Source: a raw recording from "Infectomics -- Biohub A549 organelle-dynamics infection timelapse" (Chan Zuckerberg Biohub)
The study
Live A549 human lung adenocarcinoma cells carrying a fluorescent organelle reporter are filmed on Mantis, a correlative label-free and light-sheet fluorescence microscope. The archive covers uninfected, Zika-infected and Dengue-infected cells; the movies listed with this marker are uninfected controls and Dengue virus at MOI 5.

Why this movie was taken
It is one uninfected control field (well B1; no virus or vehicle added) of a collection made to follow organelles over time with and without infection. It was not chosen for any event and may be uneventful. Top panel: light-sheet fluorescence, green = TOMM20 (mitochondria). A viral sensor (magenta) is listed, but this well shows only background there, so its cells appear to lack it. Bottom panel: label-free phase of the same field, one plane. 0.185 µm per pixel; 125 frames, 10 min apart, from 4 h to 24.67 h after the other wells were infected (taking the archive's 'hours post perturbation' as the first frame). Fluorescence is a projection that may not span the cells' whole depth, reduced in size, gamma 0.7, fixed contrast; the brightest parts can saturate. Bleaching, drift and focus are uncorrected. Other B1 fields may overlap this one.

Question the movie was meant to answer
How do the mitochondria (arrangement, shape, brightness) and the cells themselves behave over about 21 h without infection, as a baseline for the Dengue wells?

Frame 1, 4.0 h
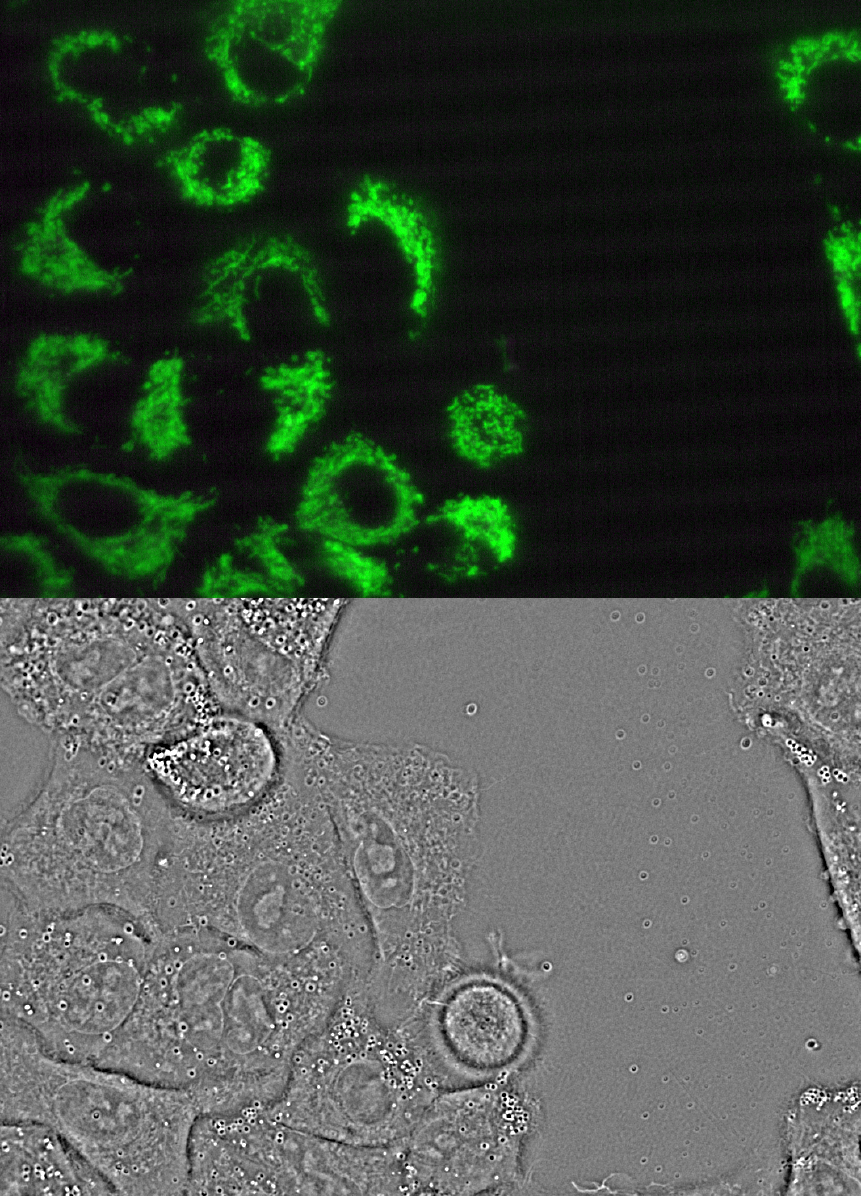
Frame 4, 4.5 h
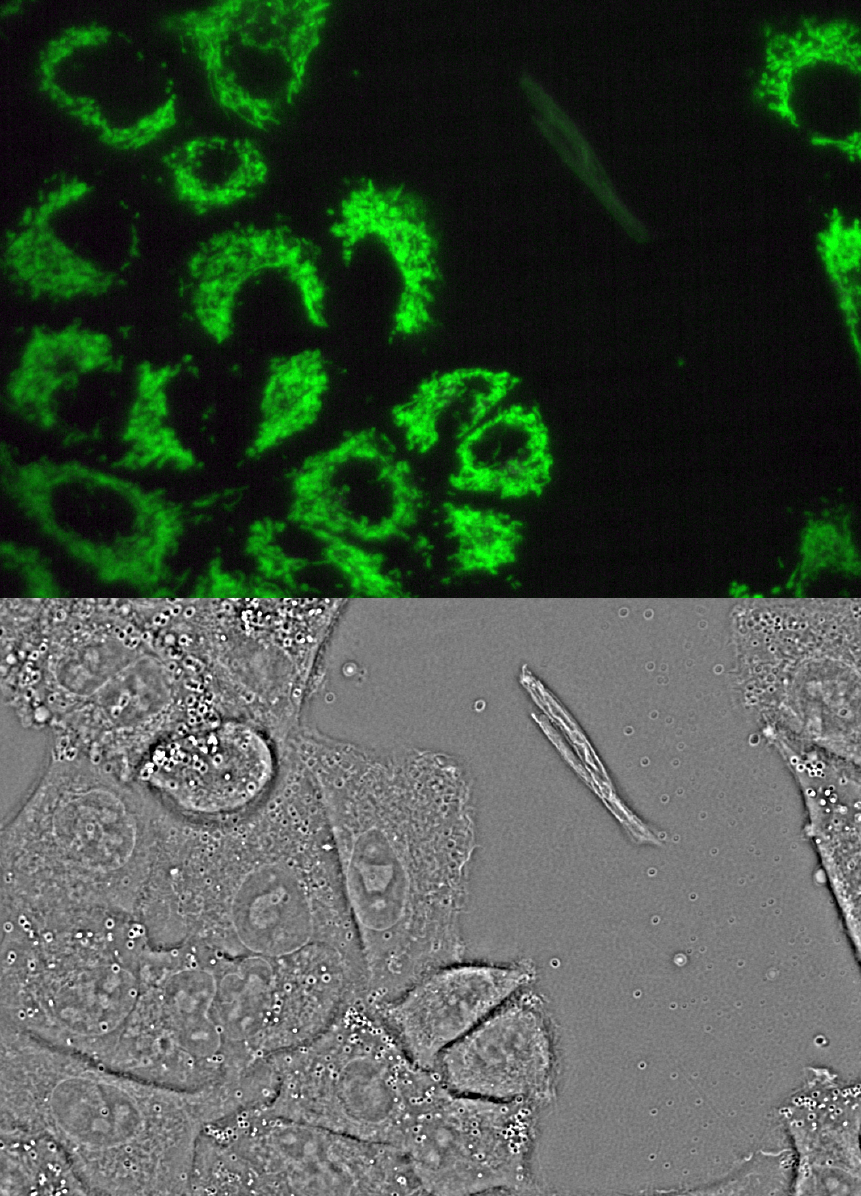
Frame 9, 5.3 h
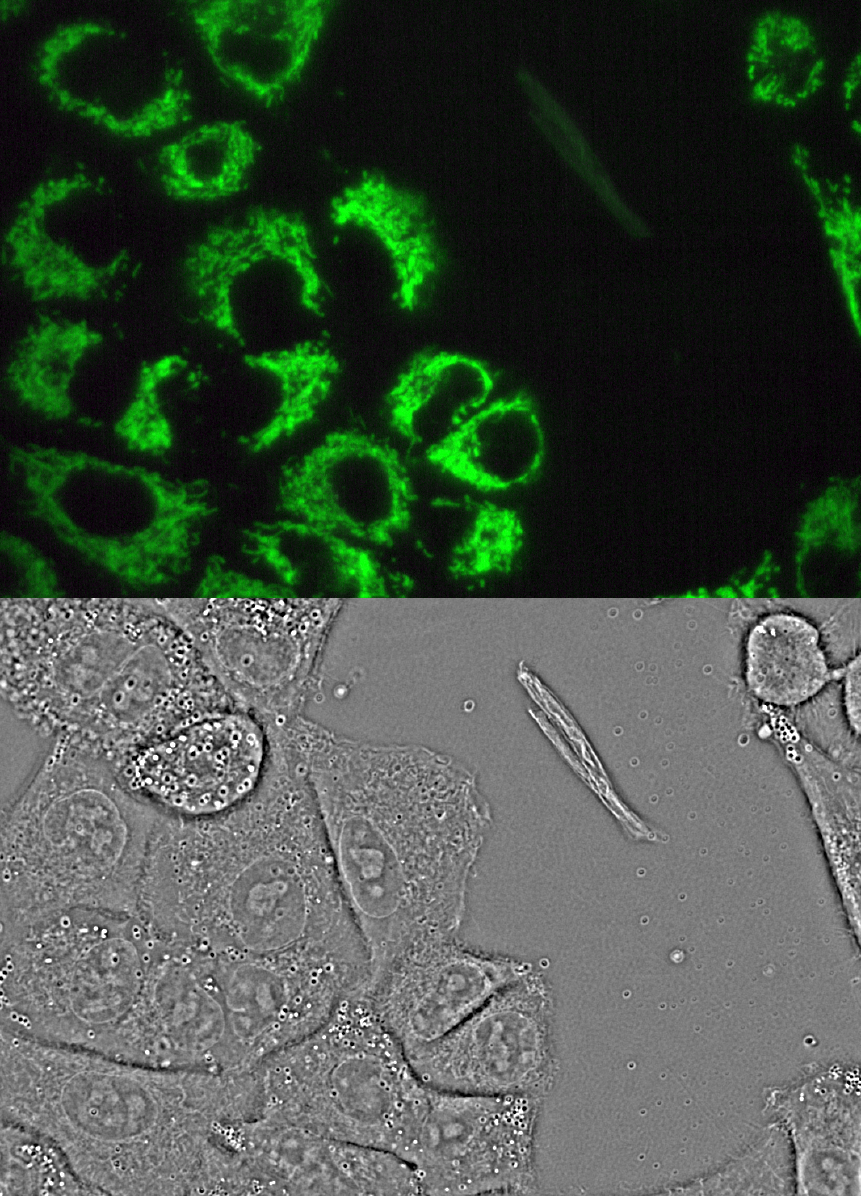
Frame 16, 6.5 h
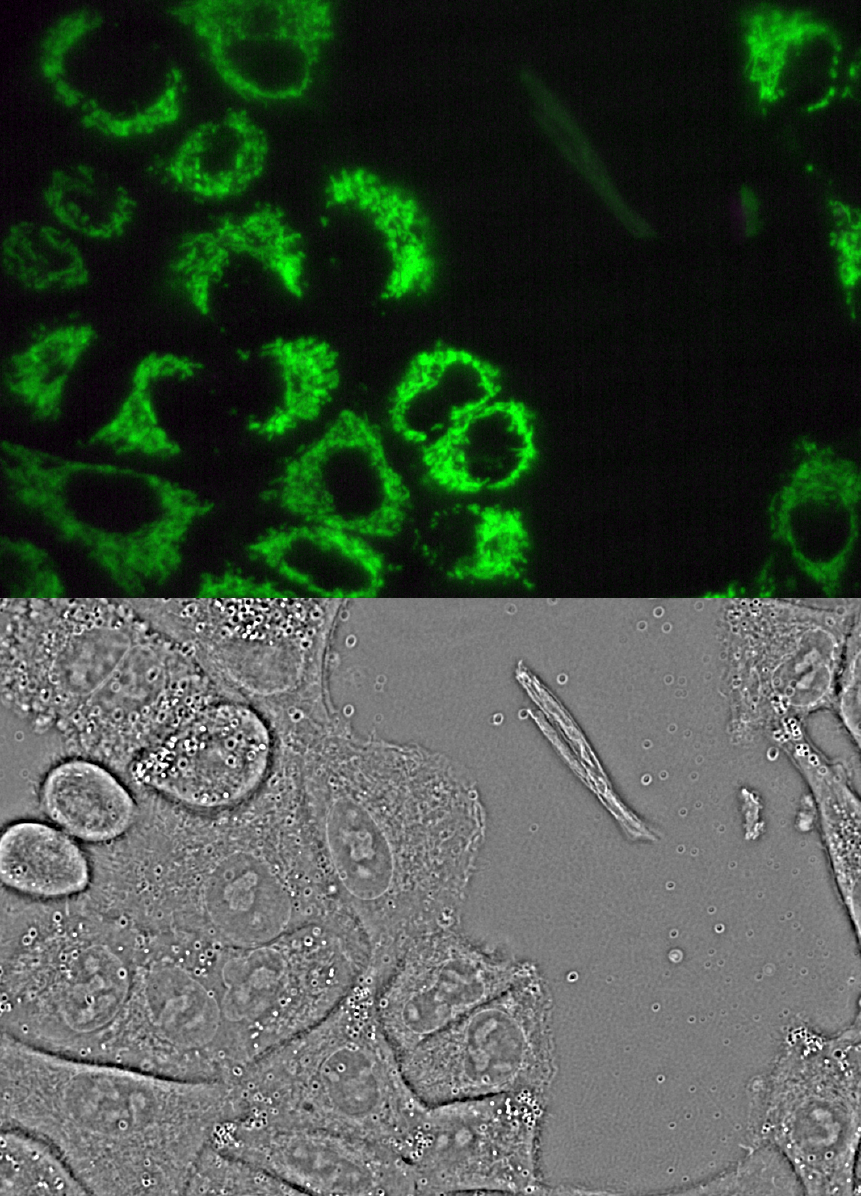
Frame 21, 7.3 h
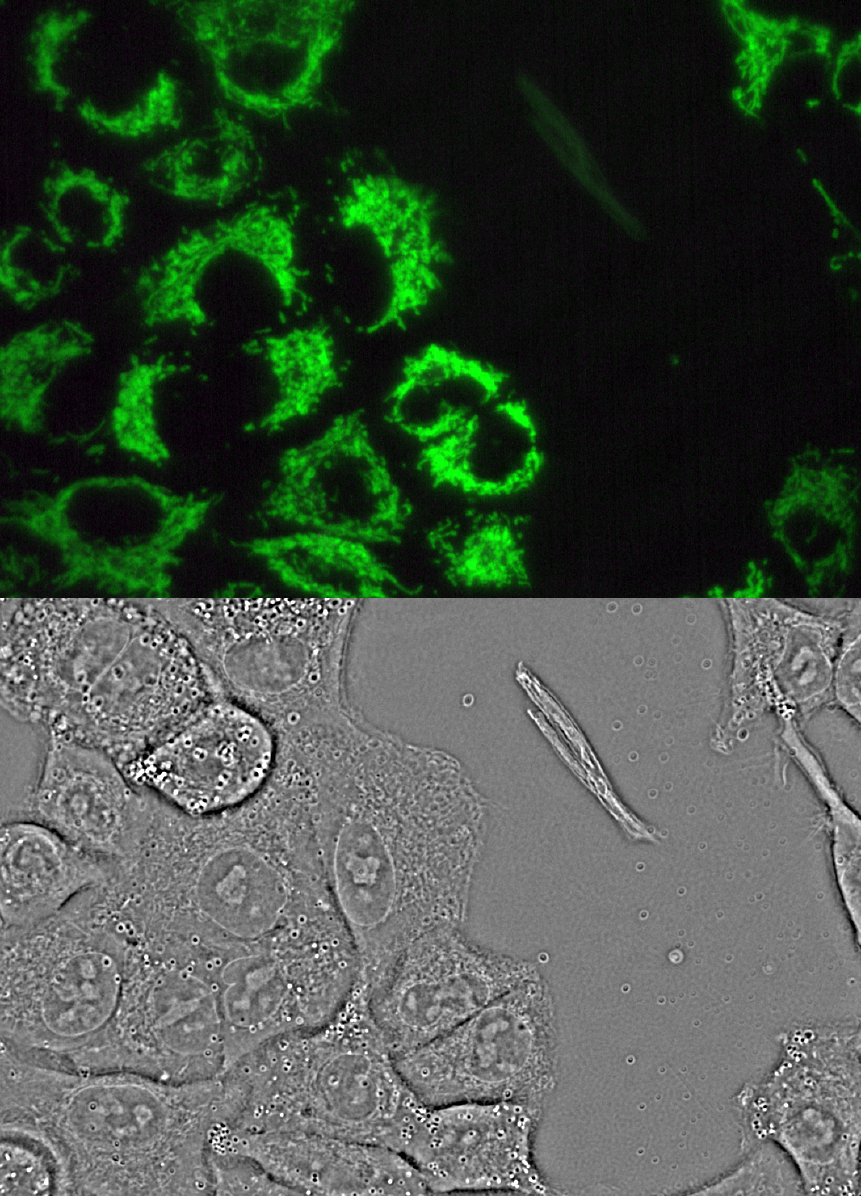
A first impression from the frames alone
Uninfected mitochondria become progressively more punctate. Seen: flat cells hold meshes and filaments early (4.5-8 h) but mostly short rods and dots by 19.8-24.7 h, including in cells that are not dividing. The earlier summary measured mean mitochondrial object length falling by about 15% here and about a quarter in three other uninfected fields, without loss of sharpness. Known: crowding, nutrient or oxygen stress, light dose and recent mitosis can all shift fission-fusion balance. Inference: a shared, virus-independent process shortens the network and would mimic or mask a Dengue effect. Cause unresolved.

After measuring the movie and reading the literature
Control cells' mitochondria steadily break into dots
Over about 20 hours of filming, mitochondria in all four uninfected fields of lung cells checked (two wells) shifted from threads towards short rods and dots, for a cause that this movie cannot identify.

What could not be tested comes first. There are no full-depth stacks, unfilmed cells, refed wells, low-light wells or unlabelled cells, so the cause is unknown, and a contribution from the projection (upright threads in taller cells appearing as dots) is not excluded.

What is seen is consistent. In 4 of 4 uninfected fields from two wells, mitochondria pass from threads and meshes to short rods and dots. In the main field the length-to-width ratio of mitochondrial segments falls from 2.37 to 2.06, their extent by 16%, and the share of round bodies rises from 0.22 to 0.29. Blurring, dimming or adding noise to early frames does not create round bodies, and early and late frames of equal sharpness still differ. The measurement separated synthetic long from chopped tubes. Gamma, scaling and size reduction are stated to be fixed, so they should not create a trend. One measurement went against the reading: skeleton object length did not fall in this field, probably because crowded mitochondria merge.

Division is not needed. In 3 of 3 followed uninfected cell windows the round share rose, including a daughter born at about 4.2 h with no later division seen in sampled frames, and a thin edge cell whose individual threads can be watched. The rises are uneven, and the fixed windows admit some neighbours. A sparse field changed as much as a dense one, against local crowding as the sole cause.

Light and ageing medium both accumulate and cannot be separated. Brighter regions were not rounder, which gives no support to simple reporter-linked light damage, though mitochondrial packing confounds the test.

The first reader's "shared, virus-independent" process is half supported. It occurs without virus, and the two Dengue fields, from one well, drift in the same direction but less: round share +0.02 and +0.06 at matched sharpness, against +0.09 to +0.12 uninfected, with threads persisting at frame 122. This contrast is fragile. One Dengue field nearly equals the main control in length-to-width change; the other has five matched frames and started rounder; a followed Dengue cell also drifted; and dying cells leave survivors. Literature on Dengue points both ways.

Imaging-induced change of mitochondrial shape is already documented; the nearest paper opened is PMC11853634. What is left is a quantified warning for this dataset: in the four uninfected fields counted, the control is a moving baseline, so Dengue should be compared at matched times. The record has no paper and does not mention it.

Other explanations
Projection of taller cells: if cells heighten or crowd, upright threads would project as dots. Needs full stacks, which were not available; the one thin edge cell followed argues against it. About 9%.
Focus, blur, noise or bleaching: against, degradation controls and sharpness matching; about 3%.
More recently divided cells late: against, the followed main cell. Windows about 2-3 h after division went L/W 2.40 (~6 h), 2.13 (~16 h), 2.00 (20.5 and 24.3 h), but the boxes include neighbours and the crops show it, so weak.
Cell-cycle phase: not excluded for the cell born at 4.2 h, which may be near its next division at the end.
Local crowding: the sparse B3 field (27 to 48% bright area) changes as much as the dense B1 field (79 to 87%). Against local contact as sole cause; not against well-wide medium effects.
Reporter stress: untested, no unlabelled control.
Dengue slows the drift: late-minus-early at matched sharpness, L/W -0.34 and -0.21 (Dengue) vs -0.38 to -0.51 (uninfected); round +0.06 and +0.02 vs +0.09 to +0.12. Against it: both fields are one well; one Dengue field nearly equals main (-0.34 vs -0.38); the other rests on 5 matched frames and began rounder (0.24); Hessian roundness rose in both (rho 0.89, 0.59); the large Dengue cell followed also drifted (L/W 2.50 to 2.24, round 0.19 to 0.25); sharpness rose late there; dying cells leave survivors.

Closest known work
Nearest opened: PMC11853634 (read in part). Laser excitation of red mitochondrial dyes induces a pearl-necklace shape in fibroblasts; its introduction states that phototoxicity affects mitochondrial dynamics. Same: imaging can itself reshape mitochondria. Different: dyes, near-continuous exposure, beaded threads; here a TOMM20 reporter, a frame every 10 min, 20 h, separate dots, cause unproven. Left as new: only the quantified time course in this A549 control set.
PMC13762018 (opened, passages): HEK293 over 4 days without medium replacement; mitochondrial size and TOMM20 depend on glucose and replacement. Same: unrefreshed culture matters. Different: no fragmentation time course.
PMC4696832 (opened, passages): Dengue cleaves mitofusins and impairs fusion in A549; viral protease gives short mitochondria. Opposite in direction to the weak Dengue contrast here.
PMC13418484 (opened, passages): calls elongation a hallmark of Dengue infection; mock Huh-7 cells show rounded or short mitochondria. Same direction as the contrast here; different cells.
PMC5131733 (Barbier 2017; could not be opened; known only from the reference list): Dengue elongates mitochondria by impairing Drp1.
PMC8718804 (abstract only): low blue light affects PC3 motility.

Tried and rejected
Skeleton length of thresholded objects: did not fall consistently with time (main rho +0.05 to +0.22), so it does not support the finding; crowded mitochondria merge. Replaced by local length/width.
Width as evidence of swelling: area/skeleton index rises with blur (0.638 to 0.689 at 0.9 px) and ridge width is flat; not claimed.
Brighter cells fragment more: not seen; dim regions measured rounder in all fields.
Dengue wells show no drift: rejected; both opened fields and the followed cell drift.
Post-division matching: boxes include neighbours; weak evidence only.

